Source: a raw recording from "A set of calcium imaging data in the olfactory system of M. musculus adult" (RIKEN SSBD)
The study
In vivo two-photon GCaMP imaging of sensory neuron cell bodies, their axon terminals in olfactory bulb glomeruli, and mitral/tufted cells. The collection was made to compare activity under different nasal airflow (natural breathing, artificial sniffing, continuous flow) and with odors at several dilutions.

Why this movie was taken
It is one recording of a benzaldehyde/ethyl hexanoate mixture series, here 'BZehx' 1:10000 (proportions unknown) with continuous airflow instead of sniff pulses; the odor itself may be pulsed. Companion files use periodic airflow or the 'EHXbz' mixture. Cells are mitral/tufted, probably dendrites in glomeruli; this, the odor and the airflow are inferred, partly from file labels. GCaMP variant not recorded. Both panels show the same 509 x 24 µm strip (0.66 µm per displayed pixel). Top: gray fluorescence, lightly smoothed. Bottom: blurred dF/F against the 41-46 s mean (black no change; red, yellow, white increasing; blue, cyan decreasing). 188 frames, 0.106 s apart, each a mean of 3 scans, cover 41.0-60.8 s of a 315 s recording. No motion or bleaching correction. Stimulus times are not recorded; the first of six presentations is inferred, from other sampled trials, at about 48 s.

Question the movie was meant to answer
Does fluorescence in the strip change around the presumed odor presentation under continuous airflow and, if so, where, when and in which direction?

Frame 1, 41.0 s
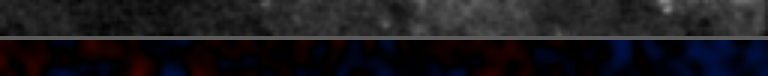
The strip probably crosses several glomeruli of the olfactory bulb, where mitral and tufted cells spread their dendritic tufts. In the mouse, each glomerulus collects axons from sensory neurons expressing one odorant receptor. Their glutamate depolarizes the tufts, and calcium enters through NMDA receptors and voltage-gated channels, brightening GCaMP. Periglomerular and other local interneurons inhibit both axon terminals and tufts, so an odor can excite some glomeruli and suppress others. Sniffing normally delivers odor in pulses and also drives airflow-sensitive sensory neurons; continuous flow removes that imposed rhythm. The experiment asks what a benzaldehyde/ethyl hexanoate mixture does to this output layer without it.

The cells are now in their pre-odor state, about 7 s before the presumed presentation. Resting GCaMP is dim and diffuse, as expected of fine, tangled neuropil, with a broader bright zone and a few bright spots that could be thick dendrites, somata or cells with higher resting calcium or expression. Departures from baseline are weak and patchy, mostly noise-like. Calcium signal is slightly below the mean around the bright spots near one end, perhaps ongoing activity or slight tissue movement. Because this frame belongs to the baseline, one snapshot cannot distinguish silence from steady firing.

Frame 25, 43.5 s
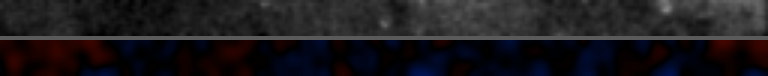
The mitral/tufted cells are still in their resting state, with no sustained rise or fall in calcium. The weak dips noted earlier near one end reverse sign several times within these 2.5 s, so they were passing fluctuations rather than a lasting suppression.

The clearest fluctuations are two weak rises of roughly 5%, at about 41.8 s and again at 43.4 s, shared by the brighter central and far neuropil and gone within half a second. Shared excitation from sensory axons, or a burst through the local network, could lift several glomeruli together. Sideways brain movement is an unlikely cause, because the tissue holds position to within a few tenths of a micrometre. Small focus shifts with breathing or heartbeat remain possible, and continuous nasal airflow would not abolish them.

These fluctuations set the bar: an odor response should be larger, outlast them and stay tied to particular glomeruli.

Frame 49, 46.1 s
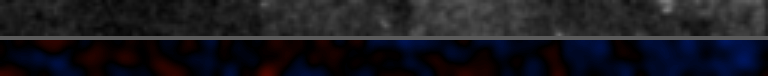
The mitral and tufted cells are now showing brief, spontaneous calcium events that respect compartment borders. At 44.0-44.1 s the brighter central neuropil rises weakly, almost edge to edge, while its neighbour stays slightly low. At 45.2 s that neighbour brightens instead, by about 8% with a sharp outer border, falls to a weak rise by 45.5-45.7 s, and then fires again more strongly at 45.9 s, by about 12%, with raw fluorescence brightening too. The central zone barely joins either event. Each compartment is roughly 70-90 µm wide, the size of a mouse glomerulus (median effective diameter about 78 µm; PMC12686850), so these are probably two adjacent glomeruli.

In mouse bulb slices, external tufted cells burst spontaneously about 2-3 times a second (PMC5776129), and gap junctions and glutamate spillover are thought to synchronize cells sharing a glomerulus, which could explain such unified, separate events. Movement is unlikely for these zone-wide rises, because the borders and bright spots hold position.

The central zone's brief dips at 44.4 and 44.8-44.9 s, with a small rise between them, may be quiet between bursts, since the baseline mean includes them, rather than inhibition. By 46.1 s only weak fluctuations remain, still before the presumed odor.

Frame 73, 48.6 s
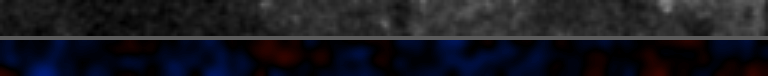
The mitral and tufted cells are still generating spontaneous events, with no clear odor response by 48.6 s. The glomerulus-sized zone that brightened at 45.2 and 45.9 s rises a third time at 46.5 s, by about 10%, with its outer border in the same place. This recurrence, about 0.6 s after the last event, strengthens the case for a real functional compartment, probably a shared burst of its tufted cells, though a residual breathing rhythm could also space events like this.

By 46.9 s both this zone and the central one are 7-9% below baseline, while the neuropil at the far end rises briefly. The bursting zone stays low until about 47.8 s, then returns close to baseline. Periglomerular inhibition or a post-burst pause could produce this trough, but a baseline mean containing earlier bursts would also make quiet look like suppression. The central zone dips just as far again at 48.3-48.4 s, so falls of this size belong to its resting pattern.

The first trough begins before the presumed 48 s odor, so it is not evidence of odor suppression.

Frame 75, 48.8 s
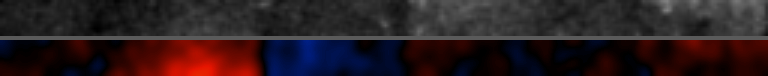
Mitral and tufted cells in a third, previously dim compartment have switched on abruptly, the first plausible odor response. Their neuropil is near or slightly below baseline at 48.7 s, then averages about 18% above it by 48.8 s over roughly 60-75 µm, about one glomerulus. The rise stops sharply at what appears to be the outer border of the earlier bursting zone, as expected if tufts of adjacent glomeruli receive different receptor inputs. The raw fluorescence brightens too, so the rise is not just a ratio taken over a low baseline.

Glutamate from odor-activated sensory axons probably depolarized these tufts together, and the timing suits an odor near 48 s. One frame cannot exclude another spontaneous burst; persistence will be the test.

The adjacent zone is weakly low, but it already was at 48.7 s, so the visible order does not support this rise causing the dip by lateral inhibition. The far bright end rises weakly from 48.7 s, still within the range of earlier fluctuations.

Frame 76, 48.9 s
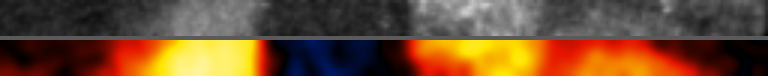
Mitral and tufted cells in several glomeruli are now strongly excited, making an odor response much more likely than another isolated burst. Within about 0.1 s, the first responding compartment climbs far above its 48.8 s level, and the central zone and the neuropil beyond it join with rises larger than any earlier event. Raw fluorescence brightens too, and a step between the central zone and the weaker neuropil beyond it suggests two glomeruli with different drive.

The first compartment leads by about one frame. In other work, stronger or higher-affinity sensory input recruits glomeruli sooner, which could explain this order, though a smaller early rise elsewhere could have been hidden in noise.

The earlier bursting zone stays weakly low between two active neighbours, so tissue movement cannot easily explain the pattern. Its dip does not deepen as they activate; it probably lacks effective odor input, with no clear added lateral inhibition yet. Persistence remains untested.

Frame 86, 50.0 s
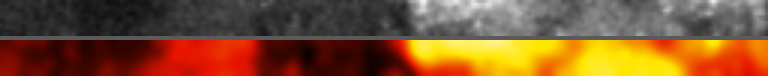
Mitral and tufted cells in the three responding zones stay above baseline for over a second, passing the persistence test and supporting an odor response. Their calcium is not steady. The first responder peaks by 49.0 s and the central zone and the neuropil beyond it by 49.1-49.3 s; all sag by 49.5-49.6 s, climb to a second peak at 49.7-49.8 s and fall again by 50.0 s. The two peaks, about 0.6 s apart, could be paced by shared sensory input or local inhibition, so continuous airflow apparently does not guarantee a steady output. The central zone, second to start, recovers first in this second bout, while the others are still near their trough, so each glomerulus keeps its own timing. Sideways movement is excluded by the fixed borders and bright spots; residual breathing could still modulate the input.

Cells at the far end join later and trail the rest by 0.1-0.2 s, peaking at about 49.4 and 49.9 s. That probably reflects delayed or slower input, and argues against a uniform brightness artifact. The first responder falls lowest of the three by 50.0 s, perhaps through adaptation or inhibition.

The earlier bursting zone loses its dip and edges 5-8% above baseline, so sustained odor suppression there is unsupported.

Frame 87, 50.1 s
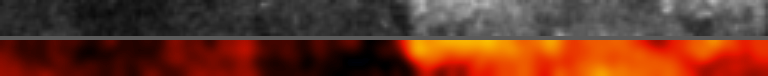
The mitral and tufted cells' response is dipping together in all the active zones, most completely in the glomerulus that responded first, whose calcium halves within 0.1 s to a weak rise of about 14%. The central zone and the neuropil beyond it lose about 40% of their elevation but stay clearly raised, so the odor response has not ended there. Either a pause in sensory glutamate release or feedback inhibition through periglomerular cells could let dendritic calcium clear; the first glomerulus probably has weaker remaining drive or stronger adaptation.

The far end, which trailed the others through both peaks, now falls with them, though less steeply. Raw fluorescence dims as well. So rapid a decline suggests that calcium entry has nearly stopped and that the GCaMP is a fast one; the bright spots hold position, so sideways movement does not explain it. The earlier bursting zone slips back to about baseline, too small a change to call suppression. As the previous dip recovered, this one may not mark the end of the odor.

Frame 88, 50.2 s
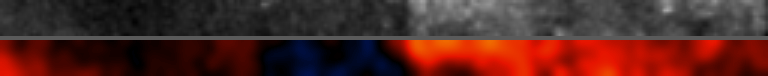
The mitral and tufted cells are still losing calcium in most responding zones, extending the dip rather than recovering yet. The central zone and the neuropil beyond it stay well above baseline, while the outermost neuropil on that side loses about half its rise. Reduced sensory glutamate release or feedback inhibition could let calcium clear unevenly, with the central cells probably keeping the strongest drive. The first responder remains only slightly elevated.

At the opposite end, beyond the first responder, the outermost cells hold or gain calcium while the others decline. This argues against a uniform brightness change and suggests a slower time course there; one frame cannot show whether the gain is real or local tissue movement.

The earlier bursting zone slips weakly below baseline as its neighbours fall. That is no deeper than its pre-odor trough, so lateral inhibition is possible but unproven; a lasting or repeated dip would be better evidence.

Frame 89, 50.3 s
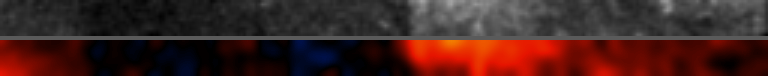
The mitral and tufted cells are now splitting into glomeruli that keep responding and glomeruli that are falling silent. The central zone stops declining and holds at about 30% above baseline, still bounded sharply by the earlier bursting zone, while the neuropil beyond it continues its steep fall, losing about 40% of its remaining rise in 0.1 s. This strengthens the case for two glomeruli with different drive: sensory input probably still sustains the central tufts, while weaker input or stronger periglomerular inhibition lets calcium clear next door. So local a fall argues against a uniform brightness change.

The first responder has fallen to baseline, with faint patches below it that are no larger than noise. The outermost cells beyond it stay elevated for a second frame without rising further, modestly supporting separate timing.

The earlier bursting zone's weak dip shrinks to a small patch, so the trough suggested at 50.2 s is not building into sustained lateral inhibition. Whether the silent zones recover will show if this is a pause or the end of their response.

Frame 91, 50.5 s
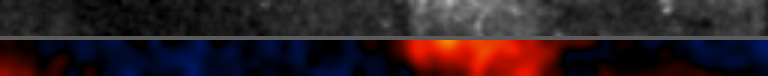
The mitral and tufted cells' response has narrowed to essentially one glomerulus. The central zone keeps most of its calcium through all three frames, while the neuropil beyond it loses its remaining rise by 50.5 s, slightly below baseline at the far end. The central zone now ends abruptly on both sides, about 100 µm apart, confirming the suspected second border. Its tufts probably still receive sensory glutamate, perhaps through a more sensitive receptor, or sustain firing through recurrent excitation. GCaMP decay alone would not readily hold calcium this steady.

The outermost cells beyond the first responder shrink to a small active patch, so their separate timing looks like a brief lag.

Weak negative signal now spreads across the first responder and the earlier bursting zone, broader than at 50.3 s. In the bursting zone it is no deeper than the quiet between bursts. The first responder is different: it had been the steadiest zone before the odor, varying by only about 1%, and has now slid from baseline to 6% below it. Lost bursts cannot explain that, and bleaching would not start just as a response ends. Reduced sensory input or inhibition is likelier; persistence would settle whether it is suppression.

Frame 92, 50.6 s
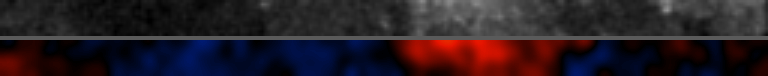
The mitral and tufted cells of the central zone, the last strong responders, are now losing calcium too, so their drive is probably weakening rather than being indefinitely sustained. Their average elevation falls from about 25% to 16% across the zone, with patches of weaker rise toward the neuropil beyond and a sharp border still facing the earlier bursting zone. Both halves lose similar amounts, so this still fits one glomerulus whose tufts share a waning input, with local differences in excitation or periglomerular inhibition. Raw fluorescence dims in the same area.

The first responder sinks further, to about 8% below baseline, well outside its pre-odor variation, so noise or lost bursts no longer explain it. The earlier bursting zone stays weakly low, and a similar patch appears just beyond the central zone's far border. Dips on both sides fit surround inhibition, but the bursting zone's is within its resting range, and the far end simultaneously returns to baseline or slightly above. Reduced sensory input to the first responder is an equally good explanation.

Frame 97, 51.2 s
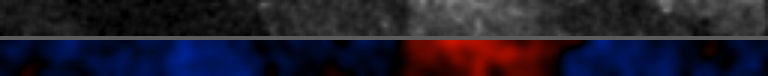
The mitral and tufted cells of the earlier bursting zone fire another brief shared event. Their neuropil jumps from weakly negative at 50.7 s to elevated by 50.8 s, stops at its usual outer border, stays high at 51.0 s and falls to about baseline by 51.2 s. This resembles the pre-odor events, so a spontaneous burst is likely, though late odor drive is possible. It also weakens any reading of that zone's dip as lateral inhibition, since quiet between bursts explains it well.

The central zone regains some calcium during the event, then slips back, so its decline is not smooth.

The first responder keeps sinking, to about 12% below baseline, most clearly in the part nearer the bursting zone, and the neuropil just beyond the central zone reaches about 10% below. Both had been excited and both now undershoot together, smoothly and far beyond their resting variation. That favors real post-response suppression, through inhibition or reduced sensory drive, over noise; bleaching is unlikely while the zones between them are at or above baseline. Both outer ends slip weakly negative by 51.2 s.

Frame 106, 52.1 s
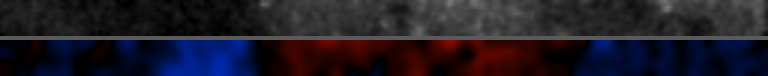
The central glomerulus's mitral and tufted cells rekindle briefly, then wind down. Their calcium climbs again at 51.3-51.4 s, strongest in the middle of the zone, falls by 51.6 s, flickers up once more at 51.8 s and lingers unevenly until only a weak rise remains at 52.1 s. Residual odor drive or another tufted-cell burst could cause this; its fixed borders favor a local event over movement.

The earlier bursting zone is weakly low through 51.6 s, near baseline by 51.8-52.0 s and weakly elevated by 52.1 s, which again fits intermittent firing better than lasting suppression.

The first responder stays clearly below baseline throughout and deepens to about 15% below, while central activity wanes. Lateral inhibition tied to the central zone's moment-to-moment activity therefore looks unlikely; slower post-response inhibition or reduced sensory input is more plausible. In other work, suppressed calcium in mitral and tufted cells often accompanies a fall in glutamate signal below baseline (PMC8059884). The raw fluorescence falls visibly as well, and the unsubtracted detector offset probably makes the fractional loss look too small in this dim zone. Recovery next door argues against uniform bleaching. The neuropil beyond the central zone also stays low, more weakly.

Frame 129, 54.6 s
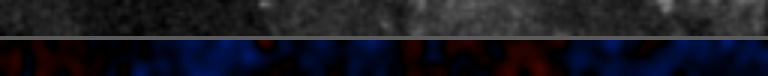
The mitral and tufted cells are returning to their resting pattern, with the odor-evoked excitation essentially over. The central glomerulus is near baseline by 52.7 s, revives to about 10% at 53.1-53.2 s, reaches baseline by 53.7 s, dips to 5-8% below it at 54.0-54.5 s and is only patchily raised at 54.6 s. Fading sensory glutamate release, then calcium clearance, probably ends the response, leaving weak intermittent firing.

The earlier bursting zone alternates between slightly low and slightly high. At 53.0 s only the part beside its outer border rises clearly, but at 53.4 s the whole compartment lifts by about 8%, so its events can recruit part or all of it. The far end also changes sign repeatedly.

The first responder reaches its lowest point, about 16% below baseline, near 52.3 s and then climbs smoothly to about half that depth by 54.6 s. Gradual recovery over seconds fits slow post-response inhibition or returning resting input and rules against progressive bleaching. The neuropil beyond the central zone also recovers, less smoothly, to a few percent below baseline.

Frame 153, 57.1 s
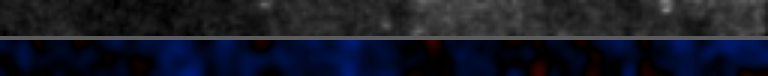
The mitral and tufted cells have returned to spontaneous activity, and the earlier bursting zone is again the most regular burster. Its neuropil rises over most of its width at 55.7-55.8 s, falls near baseline by 56.2 s, fills the whole compartment up to its usual outer border at 56.7 s and is weakly low at 57.1 s. Similar bursts preceded the odor, so shared tufted-cell firing, synchronized within the glomerulus, is the likely source. The fixed borders argue against movement.

The central glomerulus produces brief rises of its own, at 54.8 s and, across most of its width, at 55.5 s, each reaching about 6-9% and as brief as its pre-odor events. Between them it fluctuates around or slightly below baseline, with no renewed odor response.

The first responder stays low, at about 6-9% below baseline, and continues to recover very slowly. Its dip persists whether the neighbour is bursting or quiet, which makes inhibition tied to each burst unlikely. A slow return over many seconds fits lingering suppression or slowly returning sensory drive better than bleaching, which would not reverse.

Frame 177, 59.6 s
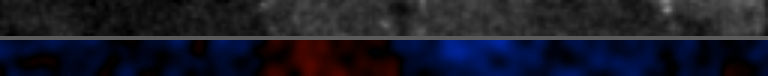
The mitral and tufted cells of the earlier bursting zone fire another strong, unified burst about 10 s after the presumed odor onset. Their neuropil is weakly low at 57.5 s, fills with calcium between sharp borders on both sides by 57.9 s, to about 21% above baseline with raw fluorescence brightening too, and is near baseline by 58.4 s. The other zones do not join, so this is probably spontaneous, glomerulus-synchronized firing rather than another odor response. A weaker rise builds patchily from 58.8 s and covers much of the zone by 59.6 s, perhaps from less synchronized firing.

The central glomerulus turns low by 57.6 s, just before its neighbour's burst begins, and stays low, deepest at 59.6 s. Lateral inhibition from that burst therefore did not start the dip, and it outlasts the burst; missing spontaneous events or slow focus drift fit better.

The first responder is now only weakly and patchily low, with brief rises in places, which makes its prolonged dip look more reversible and uniform bleaching less likely.

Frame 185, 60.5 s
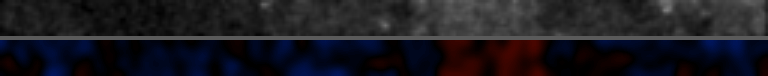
The mitral and tufted cells of the bursting zone and the central glomerulus now fire one after the other, each within its own borders. The bursting zone's weak rise is gone by 59.7 s. Its calcium then climbs again from 60.1 s, peaks at 60.2 s with brighter raw fluorescence, and is weakly low by 60.5 s, probably another synchronized tufted-cell burst.

The central glomerulus stays low through 60.4 s, whether its neighbour is quiet or bursting, so burst-by-burst lateral inhibition is unlikely. It then switches on by 60.5 s across about 70 µm, with raw fluorescence rising too. Such a quick reversal makes slow focus drift or bleaching a poorer explanation for its dip than I allowed at 59.6 s, and favors quiet between spontaneous bursts. Release from inhibition after the neighbour's burst is possible, but this is one instance. The active area leaves a gap beside the bursting zone and is narrower than the roughly 100 µm odor-responding zone, so that zone may not be one unit.

The first responder stays near baseline, with no second odor response.

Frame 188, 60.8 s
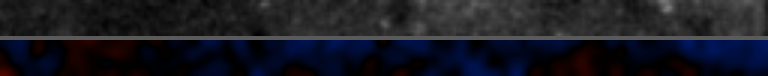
The central glomerulus's mitral and tufted cells end their event within about 0.3 s, so this was another brief burst rather than renewed odor drive. Calcium holds across the zone at 60.6 s, breaks into patches by 60.7 s and is weakly low by 60.8 s, with raw fluorescence dimming too. The earlier bursting zone deepens slightly by 60.7 s, as its neighbour fades, then recovers in part. This fits a trough after its own 60.2 s burst better than lateral inhibition from the central cells. Weak, patchy changes elsewhere, including the far end's dip, stay within earlier fluctuations. The first responder is now only about 2-3% below baseline.

Overall, the movie supports localized excitation from 48.8 s, lasting about 1.5 s in the first responder and the neuropil beyond the central zone, and 4-5 s, waning, in the central zone. Continuous airflow therefore does not prevent such responses or silence spontaneous bursting. The first responder then undershoots to about 16% below baseline and needs most of the remaining 8-9 s to recover, a lasting fall in resting calcium that its steadiness before the odor makes hard to dismiss, though whether inhibition or reduced sensory input causes it is unknown. With one presentation and inferred timing, only repeated presentations can confirm that odor caused the changes.

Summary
In each olfactory bulb glomerulus, sensory axons excite mitral and tufted cell dendrites, and calcium entry brightens GCaMP. Local interneurons can restrain this drive.

Before the presumed odor, these cells showed only weak, brief events. One glomerulus-sized zone rose as a unit at 45.2, 45.9 and 46.5 s, probably through synchronized tufted-cell firing. At 48.8 s a dim neighbouring zone switched on. By 48.9 s the central zone and the neuropil beyond it had joined, while the bursting zone between stayed weakly low. The responders showed two peaks, at 49.0-49.3 and 49.7-49.8 s, with a partial dip between; the far end trailed by 0.1-0.2 s.

The first responder reached baseline by 50.3 s and the neuropil beyond the central zone by 50.5 s. The central zone waned unevenly until about 53 s. The first responder then sank smoothly to about 16% below baseline by 52.3 s and recovered over the next 8 s; the neuropil beyond the central zone undershot by about 10%. Brief bursts continued in the bursting zone, clearest at 50.8-51.0, 53.4, 57.9 and 60.2 s, and in the central zone, as at 55.5 and 60.5 s.

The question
The movie answers this largely. Fluorescence clearly changes near the presumed odor time: three zones rise from 48.8-48.9 s, far above anything at 41-48 s, and the raw signal brightens too. The frame at 48.9 s shows where, with an unrecruited zone between responders; 50.3 s shows the central zone outlasting the others; 52.1 s shows the first responder well below baseline beside zones that are not.

There is also a decrease. The first responder's undershoot is about 15 times its resting variation, starts as its excitation ends, and reverses, so noise, lost bursts and bleaching do not explain it; the unsubtracted detector offset probably understates it. The bursting zone's dips, by contrast, match its pre-odor quiet periods.

The companion continuous-airflow recording of the strip, with the other mixture label, shows the same three zones, two peaks and a similar undershoot, so the pattern is reproducible. With inferred timing and no blank stimulus, neither recording proves that odor caused it.

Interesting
1. The bursting zone fired as a unit before and after the response but was not driven at its onset. In the companion periodic-airflow recordings it also follows the artificial sniffs more weakly than the responders do. It may be a glomerulus with its own tufted-cell rhythm and little input from this odor or from airflow. Confidence is moderate; anatomical glomerular maps, other odors and glutamate or gap-junction blockers would test it.

2. The responders' calcium peaked twice, about 0.6 s apart, despite continuous airflow, and the companion continuous recording repeats this with peaks 0.6-0.8 s apart. Fluctuating odor delivery, residual breathing or network inhibition could pace it; sideways movement does not, since the tissue holds still. Confidence is moderate for the double peak and low for its cause; recording respiration and odor concentration, and locally blocking GABA receptors, would separate these causes.

3. Response durations differed several-fold, and the briefly active first responder then stayed low for seconds. In the periodic recordings its sniff-locked signal is almost abolished for about 2 s after the response, then returns, which points to a temporary loss of airflow-driven input or strong inhibition. In other work, suppressed mitral and tufted cell calcium mostly accompanies reduced glutamate signal (PMC8059884). Confidence is high for the undershoot and low for its mechanism; glutamate imaging, sensory axon terminal imaging, a dilution series and single-component odors would test it.

